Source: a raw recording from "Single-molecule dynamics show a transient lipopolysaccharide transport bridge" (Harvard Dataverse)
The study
The authors label one subunit of the machine at a time (LptA, B, C, D or E) and film single molecules by TIRF microscopy, which lights only the side of each cell next to the coverslip. The bacteria are inferred to be live Escherichia coli. By general knowledge, these proteins carry LPS from the inner to the outer membrane.

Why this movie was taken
It is one of many recordings made to measure how long spots last (not fluorescence lifetime); others in the collection track movement or test altered LptC or LpxC inhibition. Grey is labelled LptB, the cytoplasmic ATPase of the inner-membrane complex; tag and dye are unknown. Cells are untreated, no stimulus is recorded and cell outlines are not shown. The movie has 150 consecutive frames, 0.50 s apart (0 to 74.8 s), from the start of a 200 s recording. It is a spot-rich 30.7 µm crop at 0.080 µm per pixel, lightly smoothed, background-subtracted, with fixed contrast and no bleach or drift correction. The brightest objects saturate. Spots are diffraction-limited, can vanish by bleaching, blinking or leaving the lit zone, and some may be dye on the glass.

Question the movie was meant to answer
How long do individual LptB spots remain visible at one place in untreated cells?

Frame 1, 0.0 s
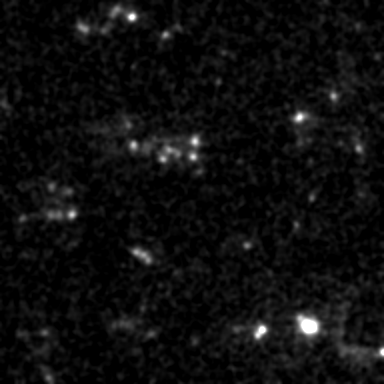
LptB is the ATPase that powers LPS export in *E. coli*. From other work, two LptB copies sit on the cytoplasmic face of the inner membrane beneath LptF and LptG, and ATP binding and hydrolysis drive LPS out of that membrane and onto LptC. LptA then links LptC across the periplasm to LptD and LptE in the outer membrane. An LptB complex docked to such a bridge should be held nearly still by the outer membrane, whereas an unbridged one can diffuse in the inner membrane and smear out during an exposure. The experiment asks how long an LptB spot stays in one place, which is a bridge lifetime only if bleaching, blinking and loss from the lit zone are accounted for.

At the start, labelled LptB is concentrated at discrete sites: several compact spots group over a few micrometres, as expected if they share one cell or neighbouring cells, though no outlines confirm this. Fainter haze around some groups could be mobile or out-of-focus LptB. Spots differ in brightness, perhaps because a complex can carry one or two labelled LptB subunits, or because complexes overlap. The saturated objects are too bright to treat as single complexes and may be aggregates or dye on the glass. One frame cannot yet separate bridged from diffusing LptB.

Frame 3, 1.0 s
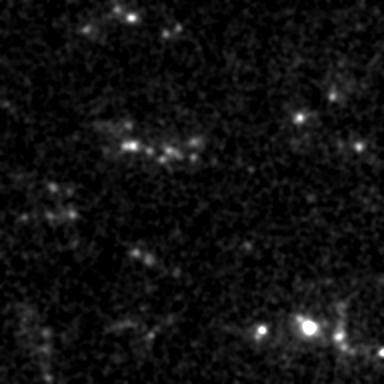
Two kinds of LptB behaviour are starting to separate. Many LptB spots stay within a fraction of a micrometre of where they began, including the isolated ones and several in the central group. A complex diffusing freely in the inner membrane would typically wander about half a micrometre or more in a second, so these molecules are probably restrained. A bridge to the outer membrane would do that, but so would dye stuck to the glass.

Other LptB changes within one or two frames. Beside the largest saturated object, LptB seen as a faint angled band, possibly mobile complexes in one or two cells, now includes a bright compact spot that was absent at 0.5 s. A diffusing complex may have docked or briefly slowed there, though a dye blinking on or entry into the lit zone would look the same. A second spot appears next to a persistent one in the central group, while a faint isolated spot is gone by 0.5 s. Its loss cannot be assigned to bridge release rather than bleaching or blinking.

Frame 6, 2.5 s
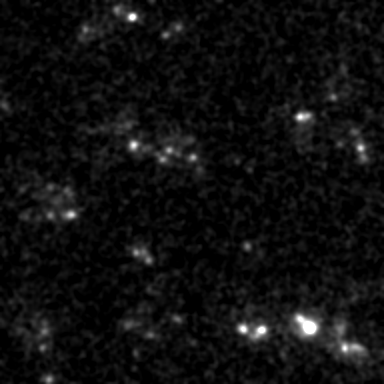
LptB is turning over at some sites while neighbouring molecules hold their places, so restrained and mobile or newly visible molecules probably share the same cells. Near the brightest spots, one LptB spot appears about 1.5 µm from a persistent neighbour and brightens from 1.5 to 2.5 s. A single dye switching on should normally need no more than one partly lit exposure, so this rise favours gradual immobilisation, movement into the lit zone or arrival of several labels. It does not prove bridge assembly.

In the angled band, the bright LptB spot noted at 1.0 s weakens at its site by 2.0 s and is gone by 2.5 s, while a weaker one about 1 µm away brightens from 1.5 s. Both sites are bright together at 1.5 and 2.0 s, so at least two labelled complexes were there and one need not have moved to the other. If the first docked, its stay lasted only about a second. By 2.5 s an arc extends from the newer spot, consistent with LptB moving during the exposure. Beyond the band, a saturating signal at the field's edge vanishes within one frame at 2.5 s; leaving the lit zone would explain this better than bleaching of many labels.

In the central group, one of two touching spots vanishes by 1.5 s while its partner stays; bleaching could explain this as readily as release.

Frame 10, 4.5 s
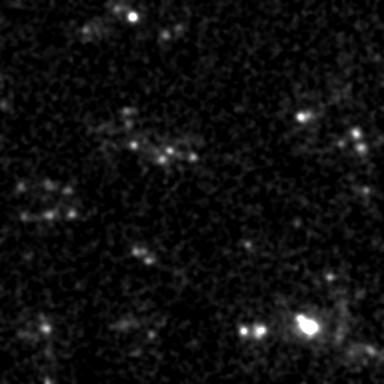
LptB in the left-hand group now sits at about six distinct sites in two rows roughly 2 µm apart, where much of its signal was haze at 2.5 s. Most of the upper row resolves only in the last frame, so these molecules have slowed or become visible; lasting docking is unproven. The spacing would suit two neighbouring cells, though that is a guess.

The LptB spot that brightened beside the persistent neighbour loses most of its signal in one frame, reappears dimly about 0.3 µm away, then is bright near its old site by 4.5 s. That weakens my immobilisation reading: a molecule alternating between slow and fast motion, or exchange between molecules, fits better. Linking these appearances as one stay would overestimate dwell time.

LptB in the angled band dims but stays compact near its site until 3.5 s, so that stay lasted about 2 s, then leaves only diffuse, probably mobile signal at 4.0 s. Another compact spot forms about 2 µm along the band by 4.5 s. An isolated spot appears abruptly at 3.0 s and stays put; with no haze around it, dye landing on glass is plausible.

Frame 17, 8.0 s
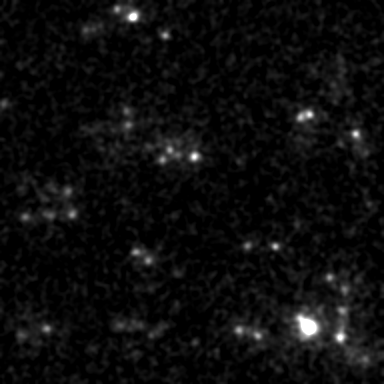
LptB in the angled band alternates between moving and pausing: a brief spot shows at 5.0 s, two bright ones about 2 µm apart at 6.5 s, only haze at 7.0 s, then one compact site at 7.5 s and three by 8.0 s, the brightest near the band's bend. Each of these stops lasts about one frame. Mobile complexes have probably slowed there, though blinking or entry into the lit zone could contribute.

The left-hand group shows contrasting residence. LptB holds three sites in the lower row throughout, but two upper-row sites give way to haze between 6.0 and 7.0 s, so those stays lasted only about 2 s. Haze after loss favours release into mobility over bleaching, without proving it.

Of the two brightest neighbouring LptB spots, one drops at 5.0 s and the other at 7.5 s, each leaving a dimmer spot 0.3–0.5 µm away. Bleaching in place would not shift a single molecule, so movement or a previously hidden neighbour is likelier, and linking them would again inflate dwell times.

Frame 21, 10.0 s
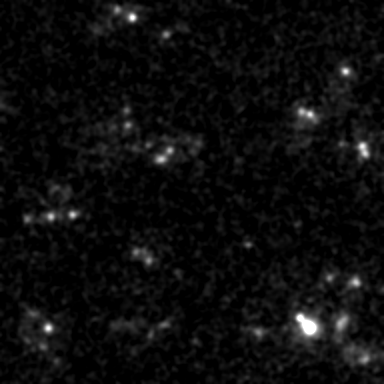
LptB keeps switching between brief pauses and apparent motion. In the angled band, the pauses at 8.0 s dissolve by 9.0 s into a band of haze; one compact site forms at 9.5 s and is smeared along the band by 10.0 s. Such short stops suit transient slowing or unstable contacts better than lasting bridges. At the band's far end, a bright LptB spot appears at 8.5 s and fades after about 1.5 s. The two brightest neighbouring LptB spots now both end: one is gone by 9.5 s, and the other, at its site for about 10 s, is dimmer and smeared at 10.0 s, which suits loosening for the second and leaves the first open.

The central group shows the contrast best: its brightest LptB spot weakens at 9.0 s, partly recovers, then gives way to curved haze, while two neighbours hold their places. Release into motion is probable there. The opposite change occurs about 4.5 µm from the upper-right pair, where haze yields a compact spot by 9.5 s that persists at 10.0 s, consistent with capture. An isolated LptB spot vanishes at 9.0 s without haze, so bleaching or blinking fits it at least as well.

The left-hand group's lower row still occupies three sites, but a dip at one allows for exchange.

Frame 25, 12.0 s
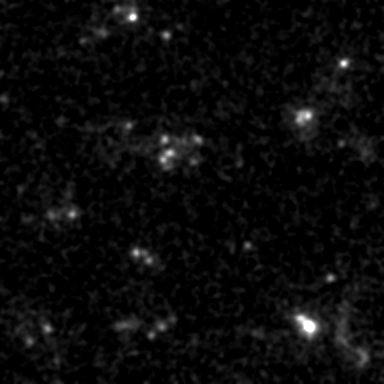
LptB continues to exchange between pauses and motion, and some longer stays now end. In the angled band, compact signal occupies positions up to about 1 µm apart from 10.5 to 11.5 s, then gives way to a band-long haze by 12.0 s, consistent with complexes moving along the inner membrane. A bright spot above the band elongates at 11.0 s, broadens and dims at 11.5 s, then disappears; that sequence favours release over simple bleaching.

At the upper right, an LptB spot dissolves into haze at 10.5 s and a compact one forms about 0.6 µm away at 11.0 s and stays. Release and recapture, or a different molecule stopping, would explain it; either way these are two stays.

The central group gains compact sites within former haze at 11.5–12.0 s, so slowing is likely there. The left-hand lower row loses one site and its middle one blurs. Two faint, isolated spots hold still without haze: bridged LptB and glass-bound dye both remain possible.

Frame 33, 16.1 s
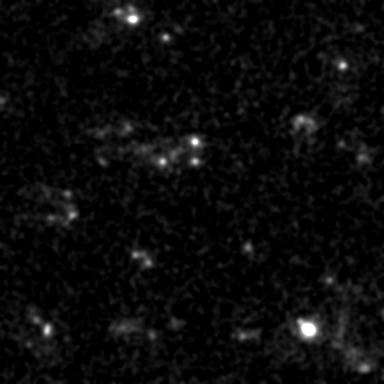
LptB now makes some stays of several seconds while neighbouring LptB keeps moving. In the central group, one LptB spot brightens by 12.6 s and holds through 16.1 s, and another below it is clear by 14.1 s. The adjoining compact sites dissolve into haze by 13.6 s, and a new one forms later, consistent with captured and mobile complexes in the same cells.

The bright pair at the upper right gives the clearest sequence: LptB dims at 12.6 s as it separates into two sites about 1.2 µm apart, both stay occupied through 15.1 s, then the signal breaks up by 15.6 s and forms an arc by 16.1 s. Release into motion fits better than bleaching.

The angled band holds longer stays as well as brief pauses: LptB at its lower end stays bright from 13.1 to 15.6 s, then weakens amid haze. A stable contact is possible, though unproven. Elsewhere in the band two compact sites at 14.1 s last a single frame. Static spots share a shift of about 0.15 µm, probably stage drift, so that is not evidence of diffusion.

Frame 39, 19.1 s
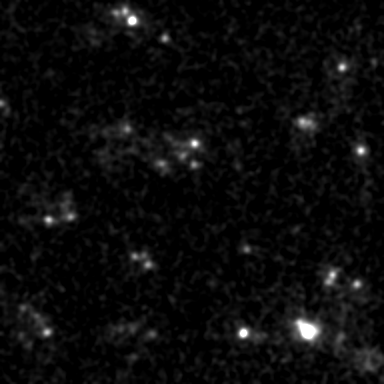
LptB becomes restrained at several sites, most clearly about 5 µm from the saturated object, where the bright neighbouring pair had been. LptB there is a faint streak almost 2 µm long at 16.1 s, is compact by 17.1 s and keeps brightening to 19.1 s at one site. Light summed over the whole streak more than doubles in that time, so this is not just the same fluorescence concentrating: further labelled LptB arrived, or a captured complex lay closer to the lit face of the cell. Allowing for drift, the site matches the one LptB occupied from 2.0 to 7.0 s, so a reused anchoring place is possible. Docking onto a bridge is a probable cause, not a demonstrated one.

At the right edge, LptB haze yields a compact spot that holds one site from 18.1 to 19.1 s. Other stays are brief. The upper-right arc condenses by 17.1 s, then splits into a dimmer double signal by 19.1 s. In the angled band, LptB at the lower end brightens at 17.6 s, divides at 18.6 s and dissolves into haze.

The central group shows the opposite counting problem: its upper spot persists, but a lower one vanishes by 17.1 s and returns to the same site, allowing for drift, by 19.1 s. Blinking or reoccupation could explain this; blinking would split one stay into two.

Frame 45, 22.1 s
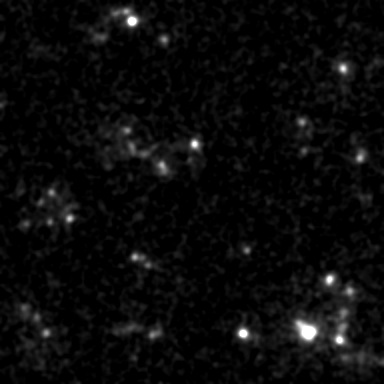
LptB is again being captured from its mobile pool while other molecules leave their sites. In the hazy band beside the largest saturated object, a bright compact spot appears at 21.1 s and stays through 22.1 s. LptB next to it remains streaked, so probably only some complexes stopped; the one-frame onset also allows a dye switching on or entry into the lit zone.

Just above, a double LptB signal dims at 19.6 s, then gives a bright spot that holds from 20.6 s. Its neighbour keeps its site until 20.6 s, then blurs, dims and ends about 0.7 µm away, which favours release over bleaching.

At the right edge, LptB becomes faint haze at 21.1 s and is compact again by 22.1 s, about 0.5 µm from its old site: release and recapture, or a replacement, but two stays either way.

The central group's upper LptB spot has now lasted over 9 s. A bridge would explain that, though its anchor is not visible.

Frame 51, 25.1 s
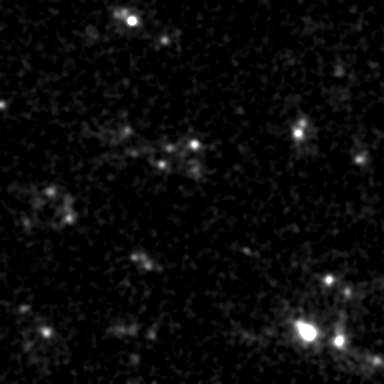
Two long LptB stays end in this interval. The bright spot that sits apart, about 5 µm from the saturated object, holds steady through 23.6 s, collapses to a faint smear at 24.1 s, returns at roughly half its signal about 0.25 µm away at 24.6 s, then leaves only haze. The smear carries only a small part of the earlier light, so most labelled LptB went dark or left the lit zone rather than spreading in view; the partial return shows that not all of it had bleached. Loosening and escape are plausible, as are blinking and replacement by another molecule.

Just above the saturated object, next to the bright spot there, LptB disperses at 22.6 s and is compact again by 23.6 s, about 0.25 µm away. Recapture that close could mean the complex stayed near its partner, a guess.

At the upper right, weak, shifting LptB gathers into a bright spot by 25.1 s, consistent with capture. About 4.5 µm away, the LptB spot present since about 11 s holds to 24.6 s, then drops to a dim remnant at 25.1 s, a stay of nearly 14 s that bleaching could also have ended.

The central group's upper LptB has now held for over 12 s, and the spot beside the saturated object for 4 s while LptB above it still streaks, so restrained and mobile pools persist side by side.

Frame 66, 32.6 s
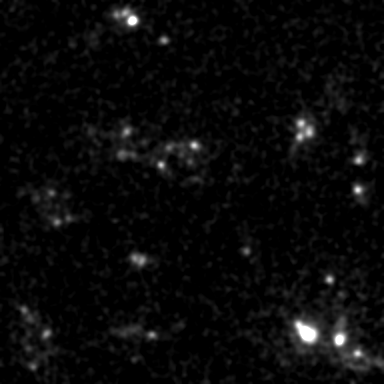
LptB continues to exchange between mobile and restrained states. Above the saturated object, LptB beside a persistent spot is smeared at 26.1 s, occupies two compact sites at 27.6 and 29.1 s, blurs at one site by 30.1 s and is almost gone by 32.6 s. The smear before and after suggests two complexes were caught and then at least one released, though bleaching could have ended the other. The persistent spot keeps its site but dims, perhaps from label loss.

The bright LptB spot beside the saturated object brightens and elongates at 26.1 s, then is compact and dimmer by 27.6 s. A second bright LptB signal joins it about 1 µm away at 31.6 and 32.1 s, and the band's total signal rises by about half, so more labelled complexes are then stopped or lit together. This stay may include several molecules.

At the right edge, LptB keeps one site throughout, while a second compact LptB spot with a hazy tail replaces faint haze about 2.5 µm away from 32.1 s, consistent with capture. Elsewhere, a bright isolated spot lasts only two frames from 28.1 s with no haze, as for dye touching the glass. The upper-right group alternates between two and three sites, so its stays are short. The central group's upper LptB is now visible at one site for about 20 s, showing that bleaching need not end a stay sooner.

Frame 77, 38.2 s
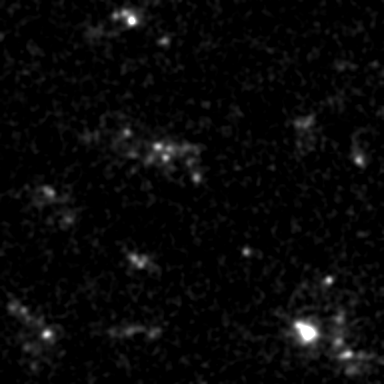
LptB leaves several long-held sites. Beside the largest saturated object, the bright spot holds through 37.7 s, about 17 s if it is the one that appeared at 21.1 s, then is weak at 38.2 s as a compact signal forms about 1.3 µm away. The complex may have escaped and been recaptured, but haze already lay there, so bleaching plus capture of another molecule fits too. Meanwhile LptB next to it pauses about 1 µm away at 33.6 s, then forms a faint trail 3–4 µm long, consistent with motion along a cell.

The upper-right LptB falls from three sites to two at 34.1 s and one, with a hazy tail, from 35.1 s. That last spot turns to haze at 38.2 s while about nine tenths of the local signal remains. Bleaching would have removed the light, so this is the movie's most direct sign of release. The brief right-edge capture fades to a faint smear at 34.1 s and is gone by 34.6 s.

In the central group, the upper LptB spot is lost after about 22 s, at 34.6 s, and the lower one after at least 20 s, by 37.2 s. At least two compact sites condense elsewhere by 38.2 s. The left-hand lower row also loses its most persistent spot near 35 s, so long stays end independently in different groups.

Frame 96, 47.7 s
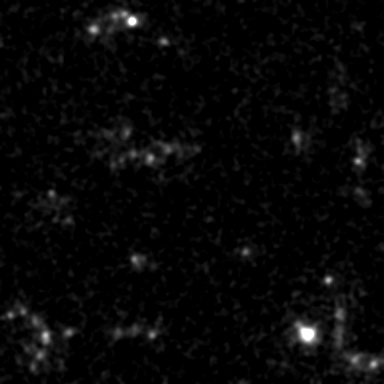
LptB beside the saturated object goes through a round of capture and release. One compact site is clear by 41.2 s, and by 43.2 s three bright sites lie 1–2 µm apart. The nearest stays occupied through 45.7 s and is gone by 46.2 s, leaving a smooth streak about 3 µm long by 47.7 s. Several complexes were probably restrained together, then at least one resumed moving along the inner membrane; bleaching alone would not create a streak. The middle site is absent at 44.7 s but occupied at 46.2 s, so blinking or reoccupation would again confuse dwell times.

The upper-right haze noted at 38.2 s has faded when a compact LptB spot forms there at 39.7 s. The local signal nearly doubles in that frame, so labelled LptB came into the lit zone rather than only slowing within it. The spot keeps its site until 46.2 s, a stay of about 6.5 s, then becomes haze at 46.7 and 47.2 s and is dim and elongated at 47.7 s. Release followed by a weak return fits, though a fall in total signal allows partial bleaching.

In the central group, both recently condensed sites give way to shifting signal, so those stays were short. At the top left, haze yields a compact spot by 46.2 s that persists.

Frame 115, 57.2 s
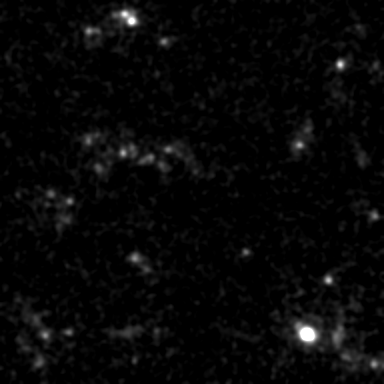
LptB at the upper right goes through a full release and recapture cycle. The loosened spot falls to haze by 49.2 s, then LptB occupies two compact sites about 1 µm apart at 50.7 s, both bright by 52.2 s. At least two complexes were therefore restrained at once. One site keeps its place through 55.7 s; the other is haze at 54.2 s, compact again nearby at 55.7 s and haze by 57.2 s, which favours repeated brief contacts over bleaching.

Toward the top right, diffuse LptB gathers into a compact spot by 51.2 s and holds one site to 57.2 s, despite blurring at 54.2 s. Capture from the mobile pool is likely. At the right edge, one of the movie's longest stays ends: LptB at one site since 22.1 s dims at 53.2 s and is gone by 53.7 s, after about 31 s. Haze appears there only later, so release and bleaching both remain open. A bright neighbour about 2.5 µm away lasts just two frames from 50.7 s, and another compact spot forms farther along by 56.3 s. At the top left, the spot formed near 46 s has dissolved into haze by 48.7 s.

Beside the saturated object, the streaked LptB condenses, shifts by over 1 µm between 52.2 and 54.2 s, then blurs again. Isolated spots without haze have not moved, so glass-bound dye still fits them.

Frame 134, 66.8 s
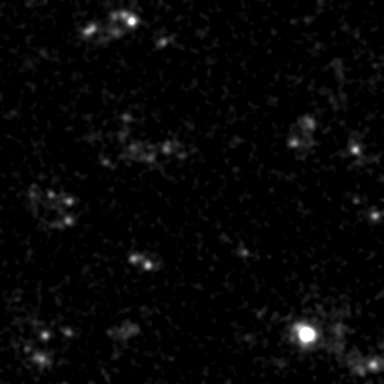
LptB's longest stays are ending at some sites while mobile LptB is caught at others. Above the saturated object, the LptB spot that had kept its site since 20.6 s, about 42 s, falls to a weak remnant by 62.2 s. A neighbour about 0.9 µm away had appeared at 59.3 s and outlasts it briefly. With no haze at the loss, bleaching fits the long stay at least as well as release.

Toward the top right, the compact spot noted at 52.2 s holds through 60.2 s, then is gone by 61.3 s; faint elongated haze follows by 66.8 s, so release is possible, but bleaching plus other mobile LptB would look the same. By 61.3 s a bright spot forms about 7 µm away, within earlier haze, and holds its site to 66.8 s. That is too far to be one complex crossing within a cell, so this is probably an independent capture.

At the upper right, LptB disperses by 58.7 s, and only brief compact sites re-form, one at 63.3 s and two at 65.8 and 66.8 s with haze between.

In the central group, one occupied site brightens from 61.3 s and is brightest at 64.8 s, then returns to its earlier level by 66.3 s while staying occupied. A second complex may have joined and left, so occupancy need not mean one molecule's dwell. The left-hand group gains a lower-row site from haze by 63.8 s while its two upper sites persist.

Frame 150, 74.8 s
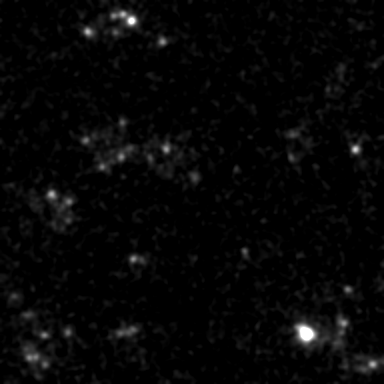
LptB beside the saturated object cycles quickly between capture and motion. Its haze sharpens into a bright compact spot at 68.3 s, smears by 69.3 s and occupies two sites at 70.8 s; one compact site at 72.3 s blurs by 73.3 s and re-forms with a hazy tail by 74.8 s. At the upper right, two sites dissolve by 69.3 s, two bright ones appear slightly elsewhere at 70.8 s and are haze again by 72.3 s. Repeated short contacts fit better than bleaching.

Several micrometres above the saturated object, a compact spot appears by 68.3 s, wanders by up to about 1 µm until 72.3 s and is gone by 72.8 s. A bright spot lies about 2 µm away from 73.3 s, but LptB was already compact within 0.5 µm of that place at 70.3 to 71.8 s, while the first spot was still visible. Two molecules that pause in turn therefore explain this better than one escaping and being recaptured; fixed dye could not wander.

At the right edge, the spot captured near 61 s keeps its site to the end, over 13 s, while one held nearby since 56.3 s is gone by 67.8 s. In the isolated pair, one LptB spot brightens briefly, then gives way to faint haze by 68.3 s while its partner stays. The brightest top-left spot also holds, so visible stays range from under a second to the whole movie, without directly measuring bridge lifetime.

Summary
From other work, LptB hydrolyses ATP beneath LptFG to drive LPS out of the inner membrane and along the LptC–LptA–LptD bridge. Docking to the outer membrane should hold a complex still; an unbridged one can diffuse. LptB here showed both behaviours, probably within the same cells, throughout 0–74.8 s. About 5 µm from the saturated object, a faint streak nearly 2 µm long became one bright spot from 16.1 to 19.1 s, but total signal there more than doubled, so arrival or entry into the lit zone accompanied any capture. Release was clearest at the upper right at 38.2 s, when a compact spot became haze while about nine tenths of the local signal remained. Other LptB stopped for a second or less in the angled band (5.0–12.0 s), whereas some stayed for 20–40 s. The upper-right group went through repeated capture and release, including at 49.2–57.2 s and 69.3–72.3 s. LptB therefore behaved as a population exchanging between restrained and mobile states. Bridge assembly and LPS flow were not visible, so linking these pauses to transport is inference.

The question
Partly. Most LptB stays were short: among spots seen at one place for at least 1 s, the median visible stay was about 2 s and a tenth exceeded about 9 s, and a second recording of untreated LptB gave nearly the same. Many others lasted a single frame. The long tail includes stays of about 14 s (11.1–24.6 s), 17 s (21.1–37.7 s), 22 s (central upper spot, 12.6–34.7 s), 31 s (right edge, 22.1–53.2 s) and 42 s (20.6–61.8 s), if each was one molecule. Several faint isolated spots and the brightest top-left site stayed throughout, so their stays are cut off at both ends and may be dye on glass. Detected spots fell by roughly a fifth over the movie, so bleaching shortens some stays. Blinking, exchange, stage drift of about 0.3 µm and 0.5 s sampling also distort them. Visible residence is broad and skewed; bridge lifetime needs a bleaching correction. Stillness alone does not prove a bridge either: another inner-membrane protein, TonB, stays within about 0.27 µm even without ligand to draw it to its outer-membrane partner (PMC5147803).

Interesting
1. LptB often stops at or near a site used before: about 0.25 µm away at 22.6–23.6 s, and from 17.6 s at the place occupied at 2.0–7.0 s. Anchoring partners may be clustered, or a released complex may stay near its bridge. Confidence is low because replacement looks the same. Two-colour imaging with LptD, compared with randomised positions, would test it.

2. LptB sites can brighten, then dim: one beside the saturated object at 31.6–34.7 s and one in the central group at 61.3–66.3 s. Neighbouring complexes may pause together, or mobile ones may simply overlap. Confidence is moderate for multiple occupancy, low for cooperation. Sparse labelling and step counting would help.

3. Mobile LptB forms streaks and curved tails (35.1 and 47.7 s), suggesting that it often remains membrane-associated; free cytoplasmic LptB should blur more uniformly. The bridge may break while LptB stays with LptFG. Confidence is moderate for membrane motion, low for the breakpoint. Faster two-colour tracking of LptB with LptC or LptF would show whether they leave together.

